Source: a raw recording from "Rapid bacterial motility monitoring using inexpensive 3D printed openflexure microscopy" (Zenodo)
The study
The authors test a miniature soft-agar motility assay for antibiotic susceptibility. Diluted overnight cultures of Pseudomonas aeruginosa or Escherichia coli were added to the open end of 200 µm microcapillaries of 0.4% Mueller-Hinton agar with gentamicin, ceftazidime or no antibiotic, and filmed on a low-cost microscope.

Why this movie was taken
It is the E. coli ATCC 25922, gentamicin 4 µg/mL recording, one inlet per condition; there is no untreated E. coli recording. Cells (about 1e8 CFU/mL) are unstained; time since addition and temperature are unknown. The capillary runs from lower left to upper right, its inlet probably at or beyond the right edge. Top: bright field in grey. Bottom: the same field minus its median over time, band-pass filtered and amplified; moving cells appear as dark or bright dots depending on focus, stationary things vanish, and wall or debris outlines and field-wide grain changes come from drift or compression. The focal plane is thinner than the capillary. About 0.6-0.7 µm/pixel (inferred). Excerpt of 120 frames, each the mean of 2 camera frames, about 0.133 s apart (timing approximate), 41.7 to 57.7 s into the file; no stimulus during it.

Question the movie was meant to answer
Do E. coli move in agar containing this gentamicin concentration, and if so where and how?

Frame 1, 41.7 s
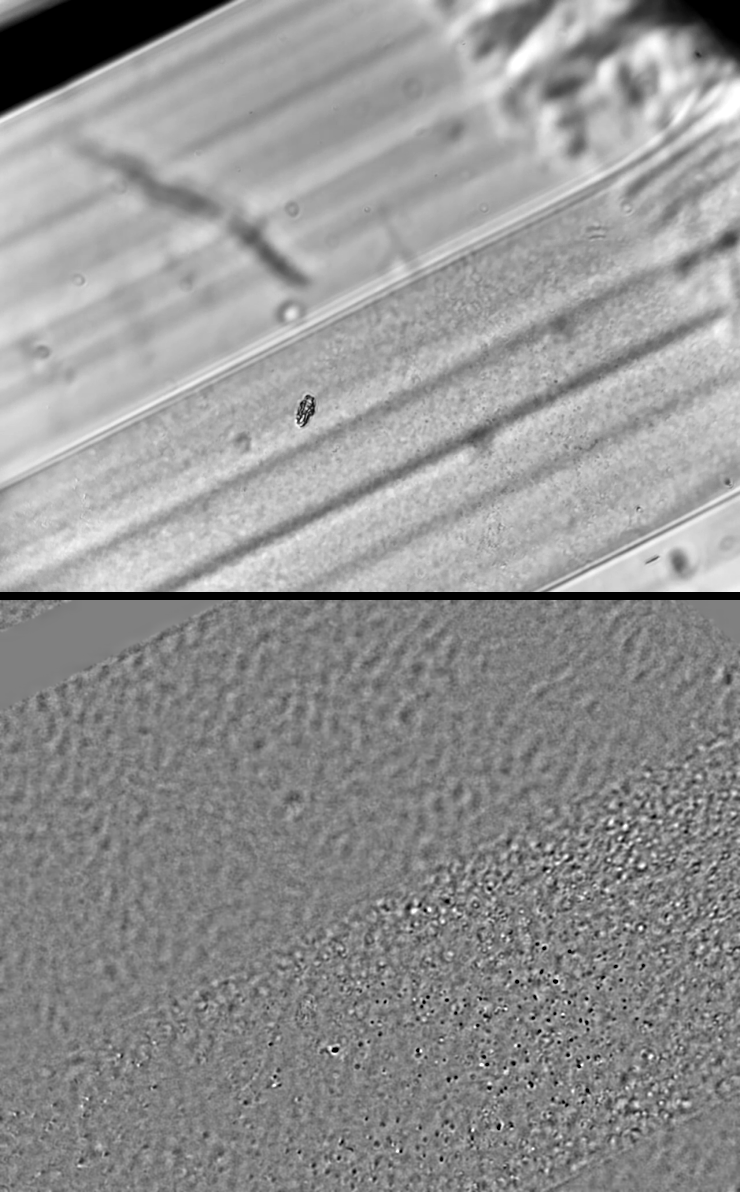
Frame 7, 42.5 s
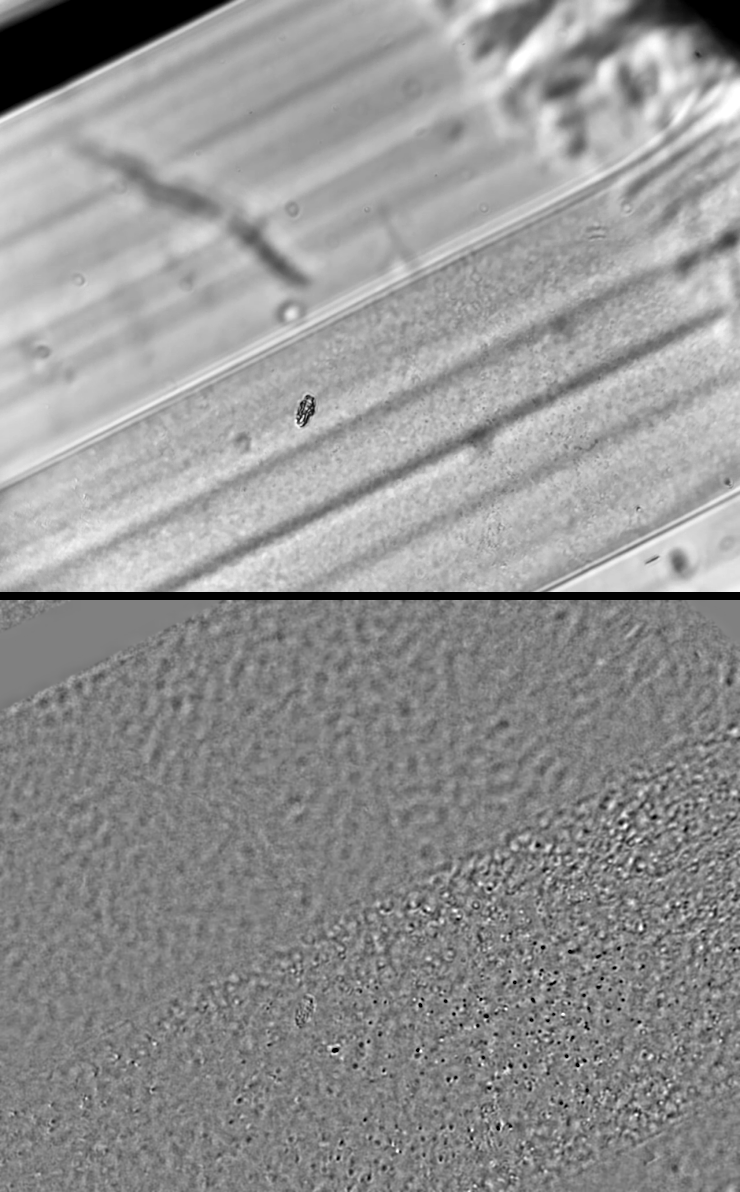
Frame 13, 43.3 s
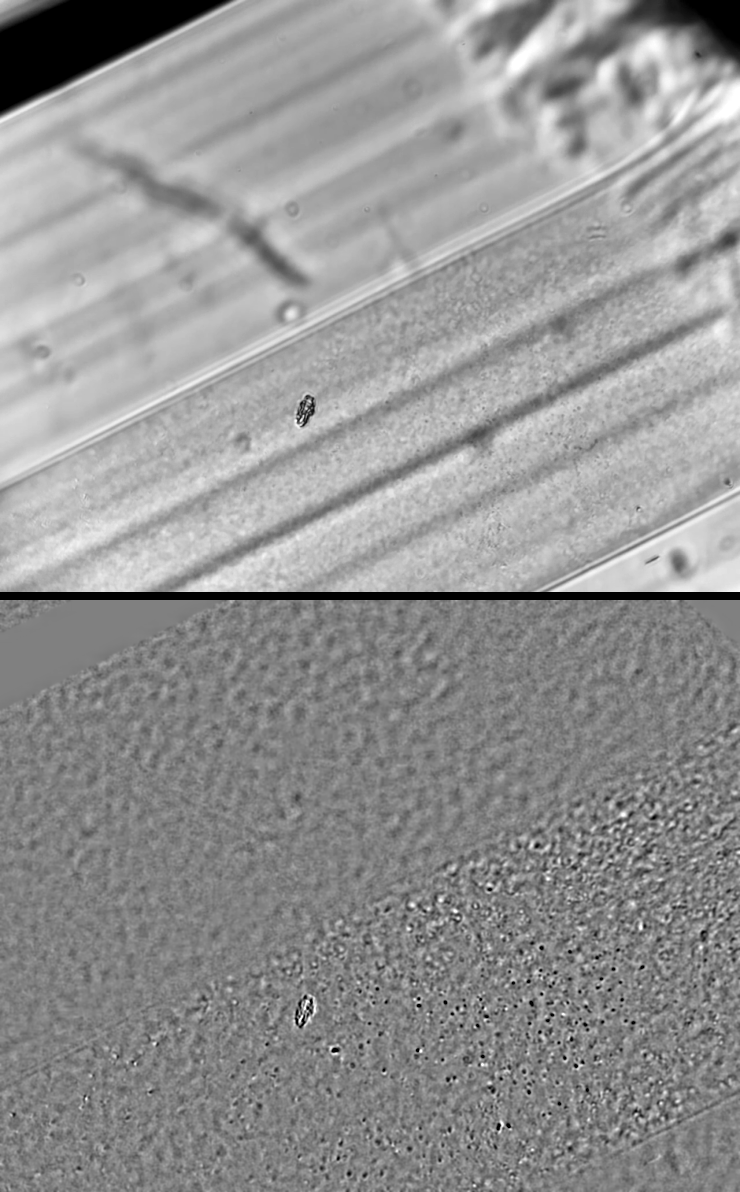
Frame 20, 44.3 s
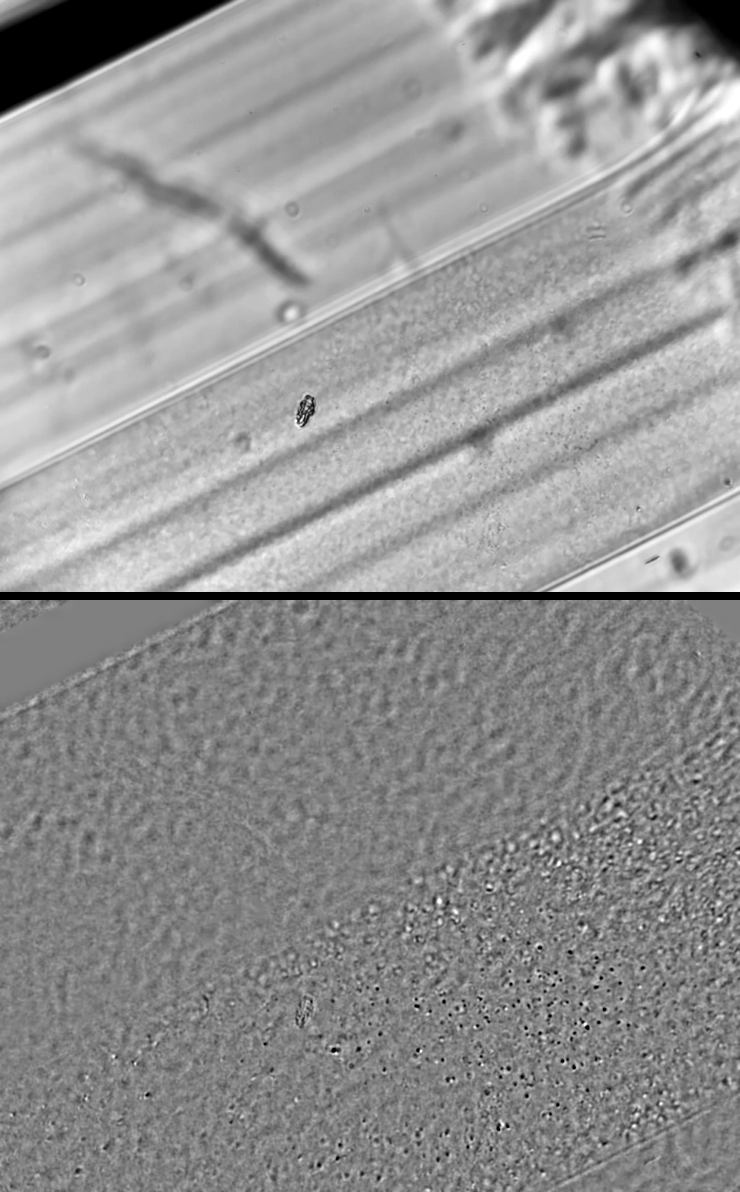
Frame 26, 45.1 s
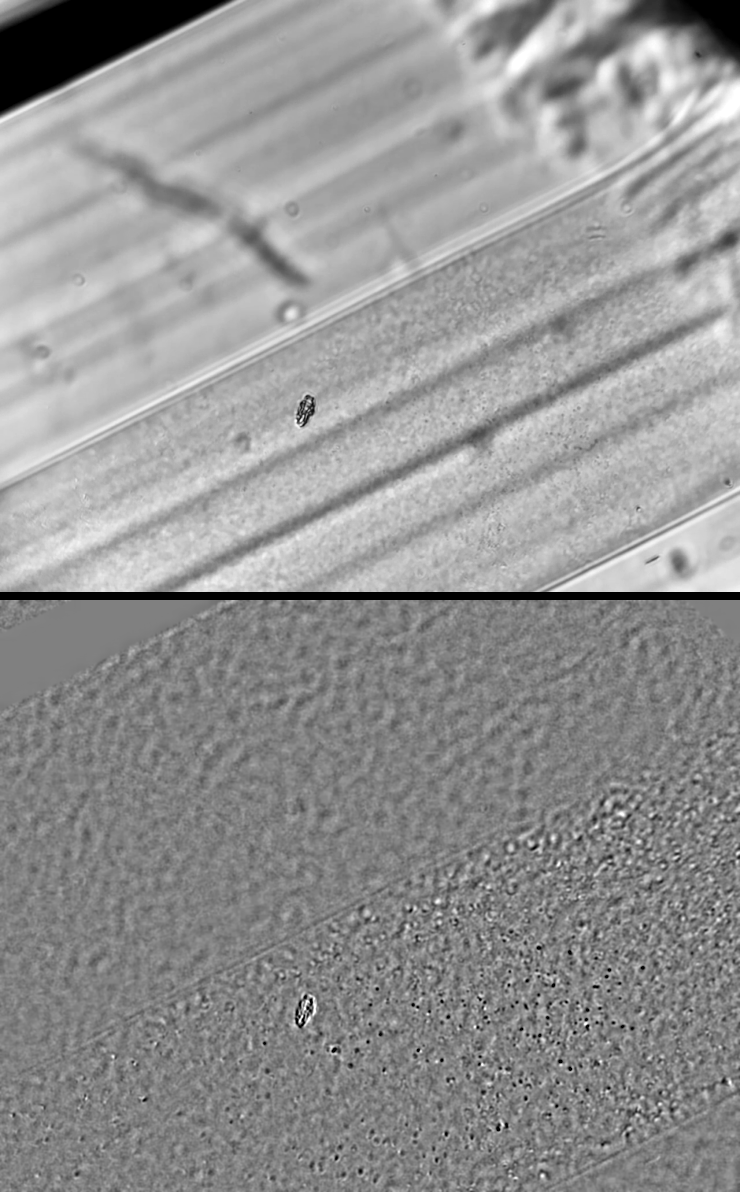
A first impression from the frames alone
Cells in antibiotic agar are carried inward along shared winding lanes, a passive transport that a motility assay could count as motility. Seen: about 85% of followed cells move away from the presumed inlet, typically at about 0.5 µm/s, and the fastest long track covers 56 µm in 16 s. Four cells pass one point at 44.0, 45.1, 49.6 and 54.1 s, each at about 3.5-4.5 µm/s, while the debris stays within about 0.2 µm. Established: E. coli runs change heading after about a second, and hops in porous media point in random directions. Inference: liquid creeping through fissures or a gel-plastic gap carries the cells. The background does not mention such a current. It could place cells deep in the agar whatever the drug does, and could bring drug-free inlet liquid with them.

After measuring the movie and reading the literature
A slow current probably carries bacteria into antibiotic agar
In one 16-second recording of E. coli at an antibiotic-loaded agar inlet, 98 of the 103 clearly tracked moving cells that travelled more than 5 µm went the same way, slowly and with passive-looking jitter, so a creeping current probably carries them, although no killed cells or beads were filmed to prove it.

What could not be tested comes first. There are no beads, killed cells, untreated E. coli or second movie here, so the cause of the motion is inferred from one 16 s excerpt. One claimed feature also failed: over the whole field, cells do not reuse each other's paths more than chance (57 shared pairs, jittered maxima 61-71).

Seen. Of 103 clear tracks with more than 5 µm net displacement, 98 lead away from the presumed inlet; above 20 µm, all 36 do. This holds in each third of the excerpt (61/65, 69/71, 60/65). Without tracking, 62 of 62 lumen windows shift inward, median 0.33 µm/s, while 25 off-lumen windows split 13 to 12. The longest track is 56 µm. The four claimed passages exist at 3.4-5.2 µm/s.

Motion depends on place. Cells crossing the same spot over 3 s apart agree in velocity (0.53, interval 0.21-0.77), and agreement fades to nothing by 30 px. Speed alone agrees weakly (0.28). The residual jitter of 117 long tracks is diffusive, median 0.21 µm²/s, as expected for an undriven rod.

Could processing have made it? Debris is static to 0.1 µm, reversing time reverses the result and synthetic diffusion gives none. Two-frame averaging smears fast swimmers and median subtraction hides stuck cells, so the counts describe slow moving cells. If frames are 0.16 s apart, speeds fall by 17%. The excerpt cannot show persistence.

Inferred. A creeping current carries these cells (about 88%); fissures or a gel-wall gap are the likely route (about 60%), the driver unknown. Against it: five outward cells, eight tracks with upstream moments, no wall-to-centre profile, no common pulse. Swimming is not excluded: bright in-focus synthetic swimmers are easily found, but dim, out-of-focus or hopping ones largely are not. They could coexist with the current; they would not explain one-way drift. Drug-free liquid entering is untested and doubtful.

Meaning. The paper scores this file '+', 100-200 µm, after about 3 min, as motility. At 0.3-1.4 µm/s a persistent current would cover 55-250 µm, so it might supply that distance; this is a possibility for this file only. The paper describes no control for it in capillaries.

Nearest known: false positives with non-motile mutants in a plug chemotaxis assay (PMC2857857) and flow carrying non-motile cells in films (PMC9476585); E. coli swimming in gels shows hopping and trapping (PMC6502825). New here is only the measured drift in this recording. Beads or killed cells in identical capillaries would decide it.

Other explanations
1) Directed active swimming or chemotaxis, about 6%: the tracked net speeds are 0.5-1.5 µm/s, one-way, with Brownian residuals; poisoned swimmers all oriented inward are not strictly excluded. 2) Whole-gel creep with embedded cells, about 3%: would not give winding paths, near-still and 4 µm/s cells close together, or free diffusion. 3) Drift, median-subtraction or linking artefact, <1%: debris static, off-lumen windows null, reversal and synthetic controls behave. 4) Current plus some swimmers: compatible and not excluded; it would add to the current, not replace it. 5) Lumen partly liquid or gel broken here: still a current; changes only the fissure picture.

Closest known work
Nearest: PMC2857857 (opened, passages): non-motile and non-chemotactic mutants give false positives in the chemical-in-plug assay. Same warning; different assay, no cell-scale current. PMC9476585 (opened, passages): hydraulic flow in liquid films carries non-motile P. putida. Same principle; surface films, not agar capillaries. PMC9699482 (opened): source; scores this same file as motility, no current considered. PMC6502825 (opened, passages): E. coli in hydrogel packings hop and are trapped, diffusive at long times; the one-way drift here differs. PMC13188907 (abstract only): P. aeruginosa in soft agar, run-reverse-pause; no drift described there. Left as new: a measured one-way, passive-looking drift in one published agar-capillary antibiotic recording. I found none reported in ten or fewer searches.

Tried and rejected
Stage drift. Linking bias. Off-lumen texture drift: null, 13/25. Went against the reading: whole-field lane reuse beyond chance; common pulsation, -0.19; wall-to-centre profile, medians 0.57, 0.26, 0.38, 0.64, 0.64, 1.19 µm/s in 30 µm strips from the upper wall; agreement of speed alone, 0.28; my earlier 'almost no swimming', withdrawn because harder synthetic swimmers are poorly detected. Outward events >2.5 µm/s: 8 tracks; of five listed, mostly cells that sit still or jump.

